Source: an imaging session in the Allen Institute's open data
# One long run splits the inhibitory cells of visual cortex by depth

Five minutes into the opening stage of its training, a mouse that had been sitting and licking broke into a run and kept going for 128 seconds. It ran only that once. Three quarters of the recorded inhibitory neurons in its primary visual cortex became more active, as expected. Then they parted company. Cells near the brain surface lost about two thirds of their rise although the average pace held, while cells a tenth of a millimetre deeper kept most of theirs.

The deeper cells were also the ones that best reported the screen. For seconds on end they told apart motionless patterns that apparently differed only in where their black and white stripes lay. During the run, one part of that signal seemed to turn upside down, as if the mouse had moved its eyes by the width of a stripe.

## The circuit and the experiment

Inhibitory neurons control when, and how strongly, the excitatory cells around them fire. Other work has sorted them into families that favour different depths. Layer 1, at the surface, holds mostly Lamp5 cells, including the neurogliaform cells that inhibit the tips of dendrites. VIP cells, which mainly inhibit other inhibitory cells, are concentrated just beneath. Parvalbumin and somatostatin cells, which inhibit cell bodies and dendrites respectively, become more common further down. The finer types differ systematically in how they follow arousal (Bugeon et al., 2022).

In this 16-week-old male mouse, all these families were targeted with the same calcium indicator, jGCaMP8s, so any assignment of a cell to a family is a guess. Eight planes, 400 µm wide and 40 to 320 µm deep, were each imaged about 11 times a second. They yielded 382 distinct cell bodies with a clear signal. Below, "upper cells" are the 150 at 40–120 µm and "deeper cells" are the 183 at 200–320 µm; the other 49 lay between. Response sizes are percentage changes in fluorescence, an indirect measure of firing.

The head-fixed mouse stood on a disc for a 15-minute introduction to a change-detection task (Groblewski et al., 2020). A stationary striped pattern, or grating, filled the screen. Every 6 to 11 seconds it turned by a right angle, 122 times in all, and a free drop of water followed about 0.12 s later. The mouse ignored the first three drops. After that, when not running ("at rest"), it licked 3.9 times a second just after a change and 1.5 times a second just before one. No pupil or eye measurements were available.

## Upper cells fade during a long run

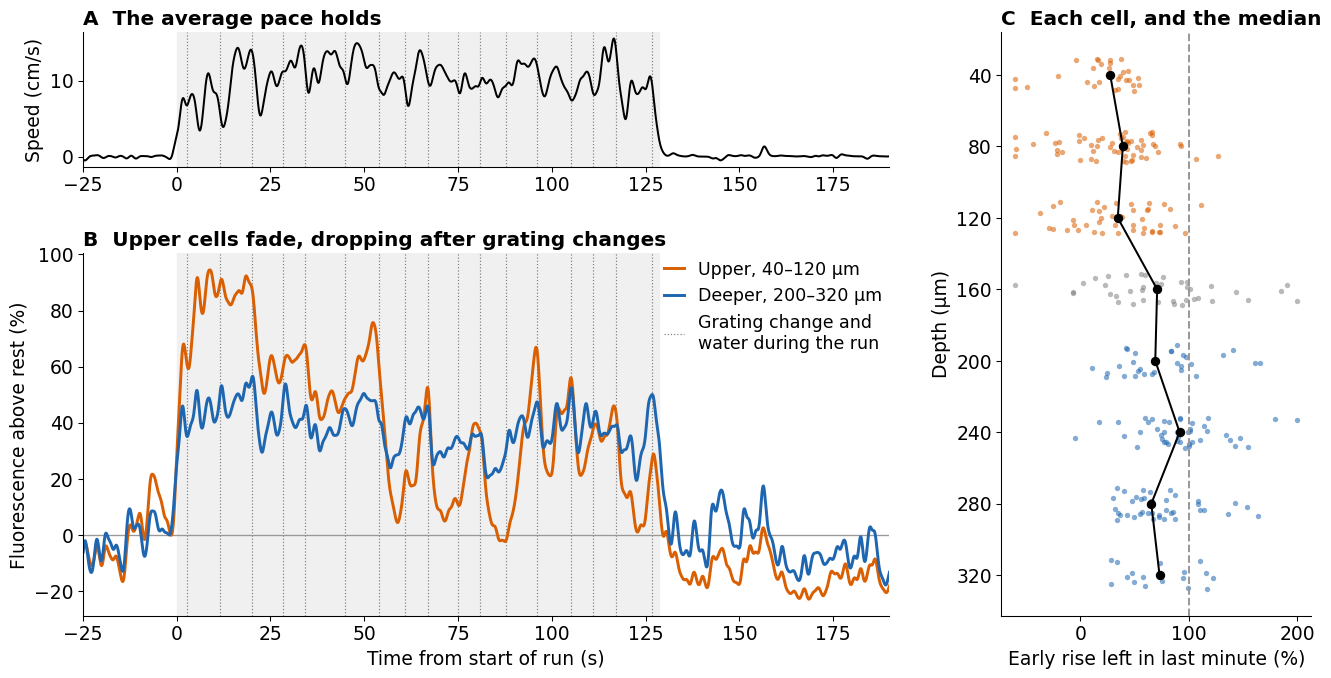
Running raised 288 cells (75%) above their level in any equally long stretch of rest, and lowered only 11. Such broad recruitment is known: with a stimulus on the screen, locomotion activates VIP, somatostatin and parvalbumin cells alike (Pakan et al., 2016).

The time course depended on depth (panel B). Among cells clearly recruited at the outset, 124 upper cells stood a median of 84% above rest in roughly the first 20 seconds, but only 27% above it in the last minute. The 130 deeper cells went from 41% to 36%. Speed was 9 cm/s in the first period and 10 cm/s in the second. The typical upper cell kept 36% of its early rise and the typical deeper cell kept 79%. The step came between 120 and 160 µm, although a fifth of the deeper cells also lost over half their rise (panel C).

The upper cells did not decline smoothly. They fell in steps timed by the task, at times almost to their resting level, and partly recovered in between. Each of their eight steepest falls came about a second after one of the run's 17 grating changes, six of them after a turn to 90° or 270°. Deeper cells dipped at the same moments, but about a third as far. The mouse also licked then, and usually slowed briefly, so the trigger could be the new grating, the drink or the slowing.

The cells could also surge without running. Twice later in the session, with the disc only jiggling, both groups briefly reached about 70% of their early running level. That is more than twice what the upper cells averaged late in the run.

A saturated indicator is unlikely to explain why the deeper cells held. Among cells with large early rises, upper cells kept 42% and deeper cells 83%. The split appeared under all four gratings, in the moments before changes, and with or without subtraction of the background glow from surrounding fibres. That glow showed a similar depth gradient itself. A slow shift of focus cannot be fully excluded, but it should brighten some cells and dim others, whereas 98% of the recruited upper cells faded.

One possible mechanism is that running delivers two signals. In other mice, noradrenaline-releasing axons follow brief rises in arousal, whereas acetylcholine-releasing axons stay active throughout locomotion (Reimer et al., 2016). The upper cells, probably rich in Lamp5 and VIP types, may weight a signal of the first kind, and the deeper cells a sustained one. That alone would not explain the timing of the falls, which suggests that new gratings or rewards interrupt the upper cells' drive. Adaptation could contribute too. Either way, speed alone did not specify the state of inhibition in this mouse. Whether the fade recurs on every long run is unknown.

## At rest, small movements outweigh the screen in most cells

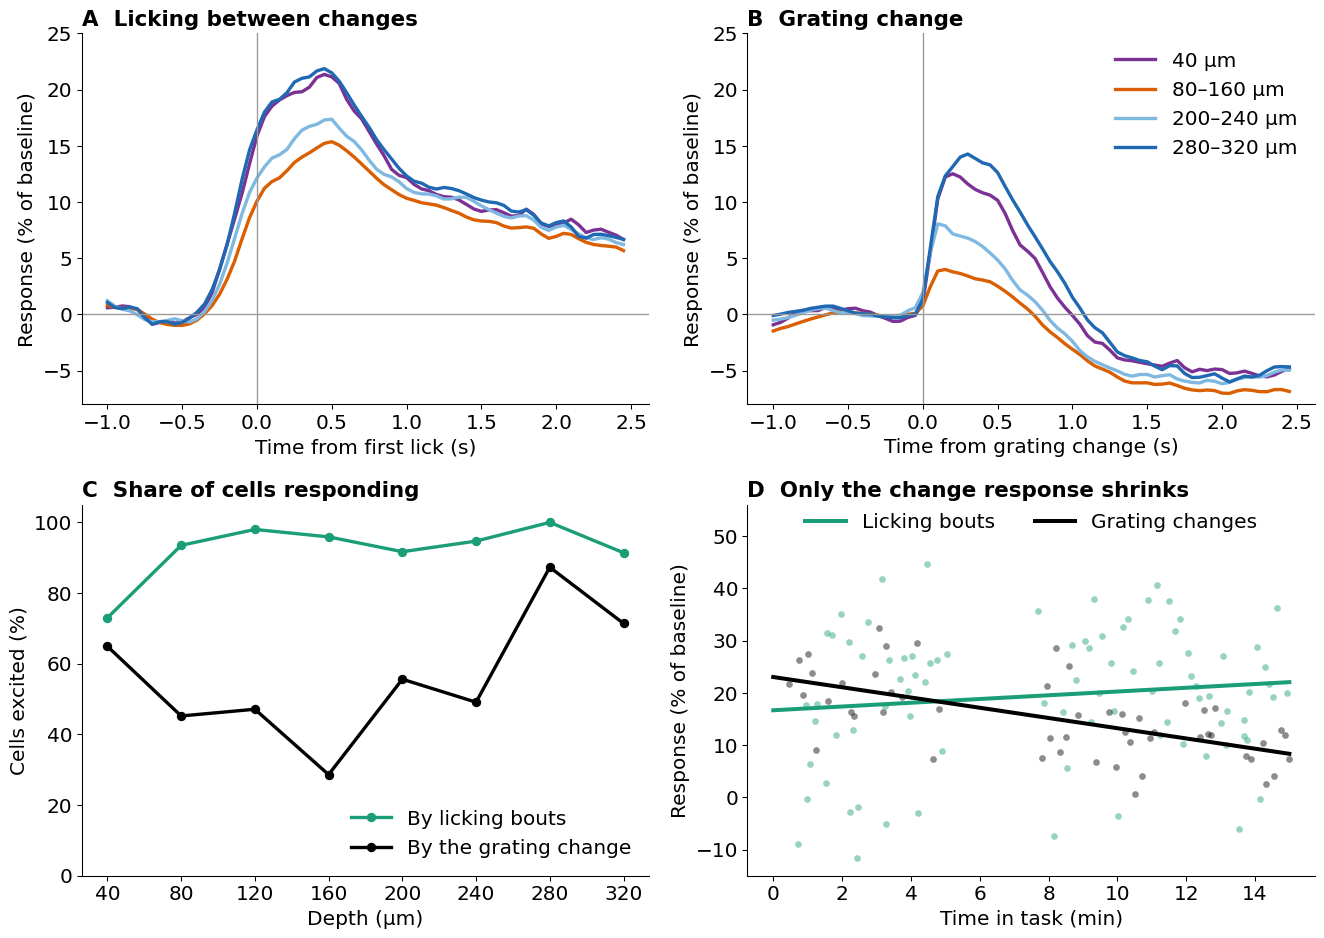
Between rewards the mouse made short bouts of licking, and nearly the whole inhibitory population rose with them (panel A). Across 86 bouts well separated from any grating change, 356 cells (93%) were excited and three were suppressed. The median rise was 14%. Even with the background glow subtracted in full, 86% of cells responded.

The cells began to rise about 0.3 s before the tongue touched the spout, about when the disc began to jiggle. They therefore seem to follow a stirring of the whole body. In held-out stretches of rest, disc movement predicted 15% of the typical cell's moment-to-moment variance and licking only a few per cent. The two together predicted 42% of the variance in the population average, against about a tenth for the gratings and their changes. Averaging cancels opposite visual preferences, however, and for a third of the deeper cells the screen was the better predictor.

Water added nothing detectable. Bouts that followed a reward contained more licks, 9.7 against 6.0 in two seconds, yet left the population no more active and perhaps slightly less. VIP cells across the cortex are known to respond to reward in a learned task (Szadai et al., 2022). No lasting reward signal stood out in this mixed, barely trained population, although a brief one could hide inside the visual response. The likely source of the bouts of inhibition is a widely broadcast movement or arousal input, with a visual contribution described in the last finding.

## A change excites the deepest recorded cells most

A grating change at rest excited 211 cells (55%) and suppressed 23. The excited cells reached half their peak within a tenth of a second, ahead of the water and the usual first lick, and were back at baseline after about 1.1 s. They responded on 14 of the 15 changes with no lick in the second before or after, although responses were larger when the mouse licked promptly.

The response did not simply grow with depth (panels B and C). It reached 65% of cells at 40 µm, 41% at 80–160 µm and 81% at 280–320 µm. Averaged over all cells at those depths, it peaked at 13%, 4% and 14%. The surface peak is the less secure: the median cell there reached only 7%, against 12% in the deepest band, and its lead over the middle band became marginal with the background glow subtracted in full. The middle band was healthy and responsive, since over 90% of its cells followed the licking bouts. The dip that follows the peak in panel B largely reflects earlier licking dying away; it vanished from the typical cell when the mouse had been quiet beforehand.

This profile would fit the known anatomy, in which thalamic axons end both in layer 1 and around layer 4. The band between may be dominated by VIP cells, which respond poorly to high-contrast gratings (Millman et al., 2020). Running did not obviously amplify the response: its first quarter-second averaged 15% during the run and 15% after quiet moments at rest.

## The change response halves in a quarter of an hour

The change-excited cells responded less and less (panel D). For changes not preceded by licking, their early response fell from 21% in the first quarter of the resting trials to 10% in the last. It shrank in 200 of the 211 cells, in upper and deeper cells alike.

The cells were not bleaching or losing their ability to respond. Overall brightness changed by only 3%, and the same cells' response to licking bouts held up, at 15% early and 17% late. The loss was specific to the sudden change, even though every change announced water.

Habituation of the visual input is the simplest explanation. Waning interest is a real rival, because the mouse's first lick after these changes slowed from 0.5 to 1.1 s over the same period. The decline survived allowance for lick timing, disc movement and prior activity, and it was already present in the first tenth of a second of the response. That favours a sensory origin, but a falling level of attention could act just as early.

## Deeper cells keep reporting where the stripes lie

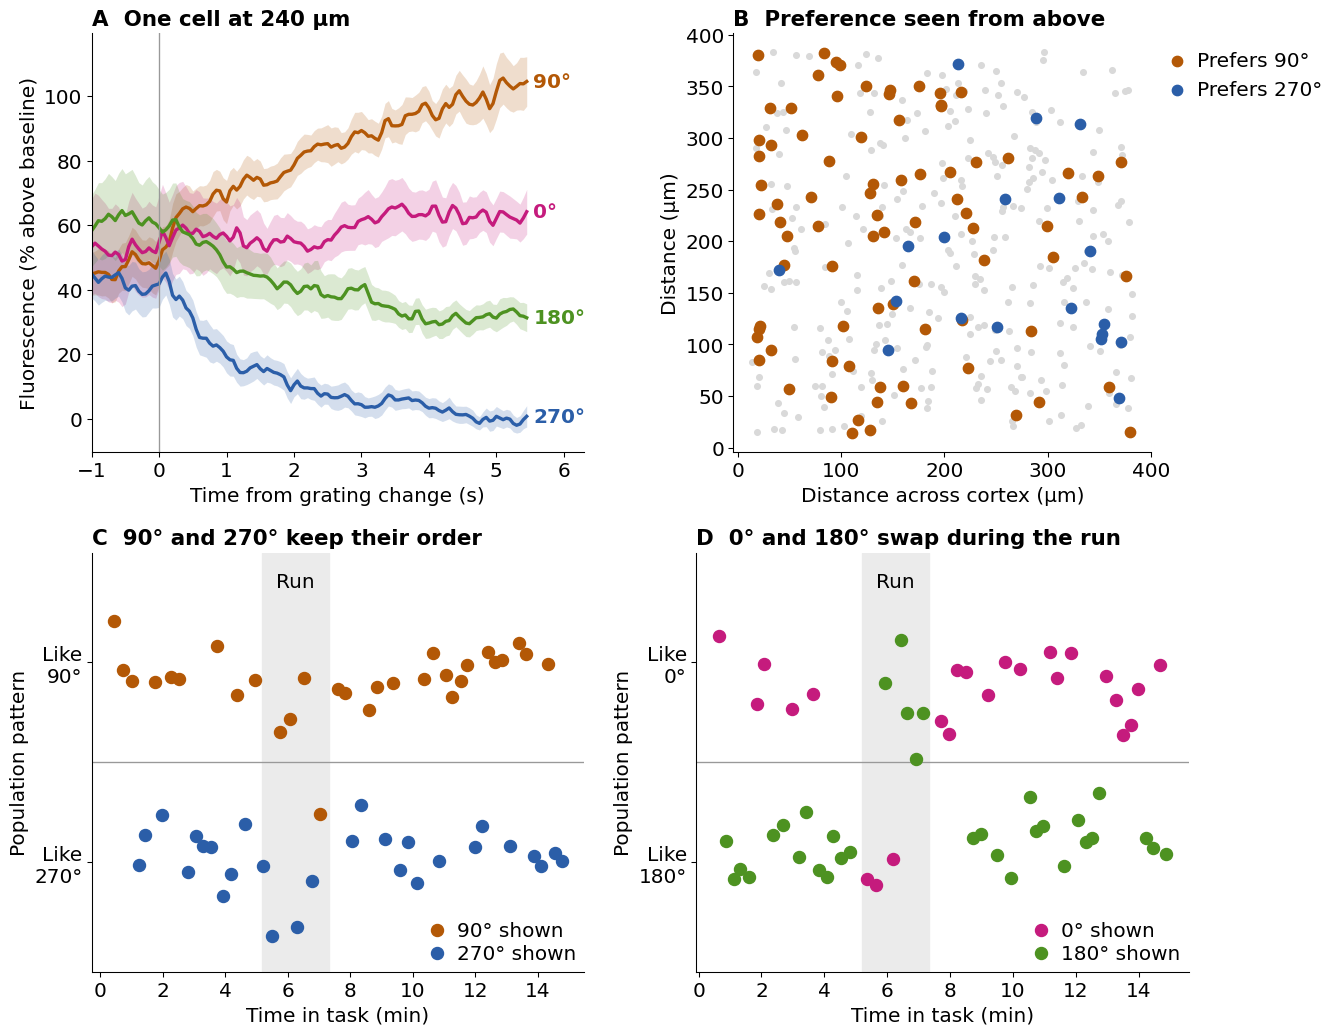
The grating appeared at four angles. Those at 0° and 180° share one orientation, and those at 90° and 270° share the other. Within a pair, only the placement of the stripes can differ. The published protocol for the next training stage centres a black–white edge on the screen; if that held here, a half turn exchanged black and white.

A cell that cared only about orientation would treat the two members of a pair alike. Many did not. Between 2 and 5.5 s after a change, well after the initial burst, 133 cells (35%) distinguished the members of at least one pair. Only 52 (14%) preferred one orientation overall. The cell in panel A, one of the clearest, climbed for five seconds under the 90° grating and sank to baseline under the 270° one.

Stripe placement mattered to 52% of deeper cells and 17% of upper cells. Shared arousal fluctuations masked some selectivity, and discounting them narrowed the gap. The population as a whole identified which of the four gratings was showing on all 99 held-out resting trials, where chance is about a quarter, and even the upper cells alone managed 95%. The whole population was still 98% correct five seconds after the change. Unlike the initial burst, this sustained signal stayed strong to the end of the session.

The preferences formed a rough map (panel B). In the third of the field at one side, 44 of the 45 selective cells preferred 90° to 270°. In the opposite third, only 13 of 24 did. The other pair showed a weaker, less stable gradient running roughly crosswise. The background glow carried similar gradients and may exaggerate the map. However, cells with opposite preferences lay among one another even before any background correction, which neither that glow nor stray light from the screen would produce.

The probable cause is the map of visual space in the cortex. Neighbouring cells view neighbouring parts of the screen, and under a coarse grating those parts are steadily dark or steadily bright. An inhibitory cell that pools local input would average away orientation, which varies from one excitatory neighbour to the next, yet retain the light and dark that its neighbours share. On this reading, a motionless image leaves a lasting imprint on the inhibition in the lower part of layer 2/3.

## During the run, one pair of gratings seemed to trade places

At rest, the population's pattern of activity matched the correct member of the 90°/270° pair on 50 of 50 trials, and of the 0°/180° pair on 49 of 49. During the run it still matched 90° and 270° correctly on seven of eight trials (panel C). For 0° and 180° it pointed the wrong way on all eight, one of them only narrowly (panel D). When the mouse stopped, the original pattern returned.

Individual cells show the same swap. Of the 67 that distinguished 0° from 180° at rest, 59 reversed their preference while the mouse ran. Across those cells, resting and running preferences had a correlation of −0.63. For the other pair, about a third of cells reversed and the correlation was +0.59.

A change in gain would not reverse preferences, and would not single out one orientation. A sideways shift of gaze would do both. By the usual convention, 0° and 180° are vertical stripes. Moving the eye sideways by about one stripe puts white where black had been, while leaving horizontal stripes much the same on the retina. Head-fixed mice are known to move their eyes mainly horizontally, by 10–20° on average (Meyer et al., 2020). The cells may thus have been faithfully reporting the retinal image of a mouse that held its eyes differently while running.

This is the most tentative finding. The eyes were not measured, the effect was not predicted, and it rests on eight presentations in one run. The three 0° trials tended to come earlier than the five 180° trials, although 56 cells still reversed after allowing for a steady drift. Because cells fluctuate together, a cell-by-cell reversal this strong would arise from arbitrary relabelling of those trials about 7% of the time.

## Removing the grating rouses some cells and silences others

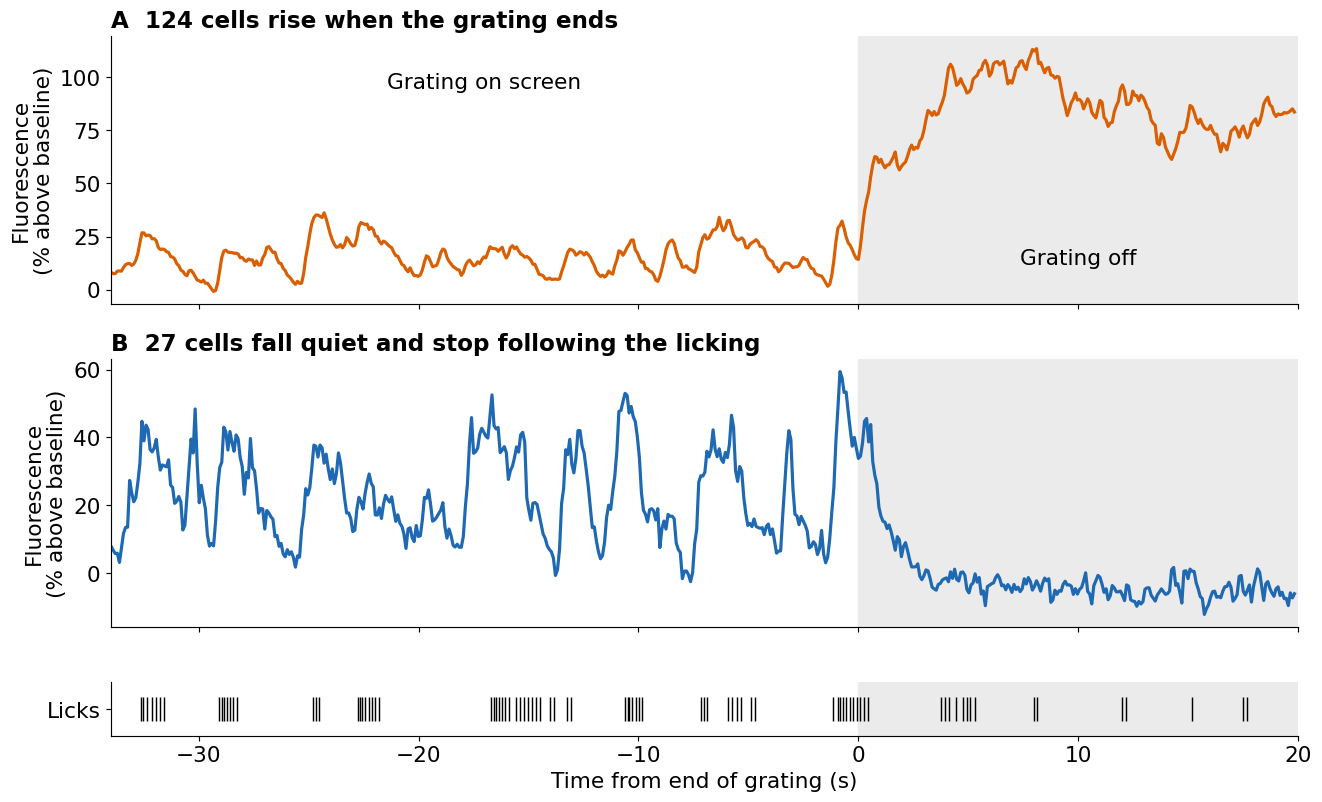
When the grating ended, presumably leaving a blank screen, 124 cells (32%) rose above their level in any equally long resting stretch of the task (panel A). The mouse was still at rest. The cells stood a median of 56% above their resting average, which is higher than the figure's baseline, and were still 45% above it in the final eight seconds of the 20 recorded. They were commonest at 160–240 µm. Across the population, cells that responded less to grating changes tended to rise more (correlation −0.43).

The grating may have been holding these cells down. Large or high-contrast gratings are known to suppress many VIP cells and the related Sncg cells (Millman et al., 2020; Bugeon et al., 2022). But the grating ended only once, and surprise, a change in screen brightness or rebound from adaptation could all contribute.

Another 27 cells (7%) did the opposite, falling 29% below their resting average (panel B). All 27 were excited by grating changes. With the grating on, they had been strong followers of licking, rising 32% with each bout. During five bouts without it they did not respond (−1%), although the disc jiggled as much. Those bouts were short, but similarly short bouts with the grating on still gave 18%. Cells picked independently, for being quiet before the task began, behaved the same way. The dependence was not absolute, since one larger movement before the task lifted the 27 cells by 13%.

So part of what looks like a movement signal in these cells seems to need something to see. In keeping with this, the 145 cells with any preference among the four gratings responded more to licking bouts under their favourite grating than under their least favourite, 23% against 14%. Arousal may multiply an existing visual drive. Somatostatin cells behave this way during locomotion, responding with a stimulus present but much less in darkness (Pakan et al., 2016). Alternatively, each fidget may move the eyes and sweep the stripes across the retina. This session cannot separate the two.

## What the session suggests

In this mouse, the inhibitory population rose as one whenever the animal stirred, but beneath that common signal it was layered. Upper cells responded most to the start of a run, fell back after changes and rewards, and were less often selective for the standing image. Deeper cells stayed active as long as the run lasted and appeared to keep a steady record of the light and dark before them. Whether this division follows the molecular families, and whether it survives learning, are questions that need identified cells, eye tracking and more than one run.

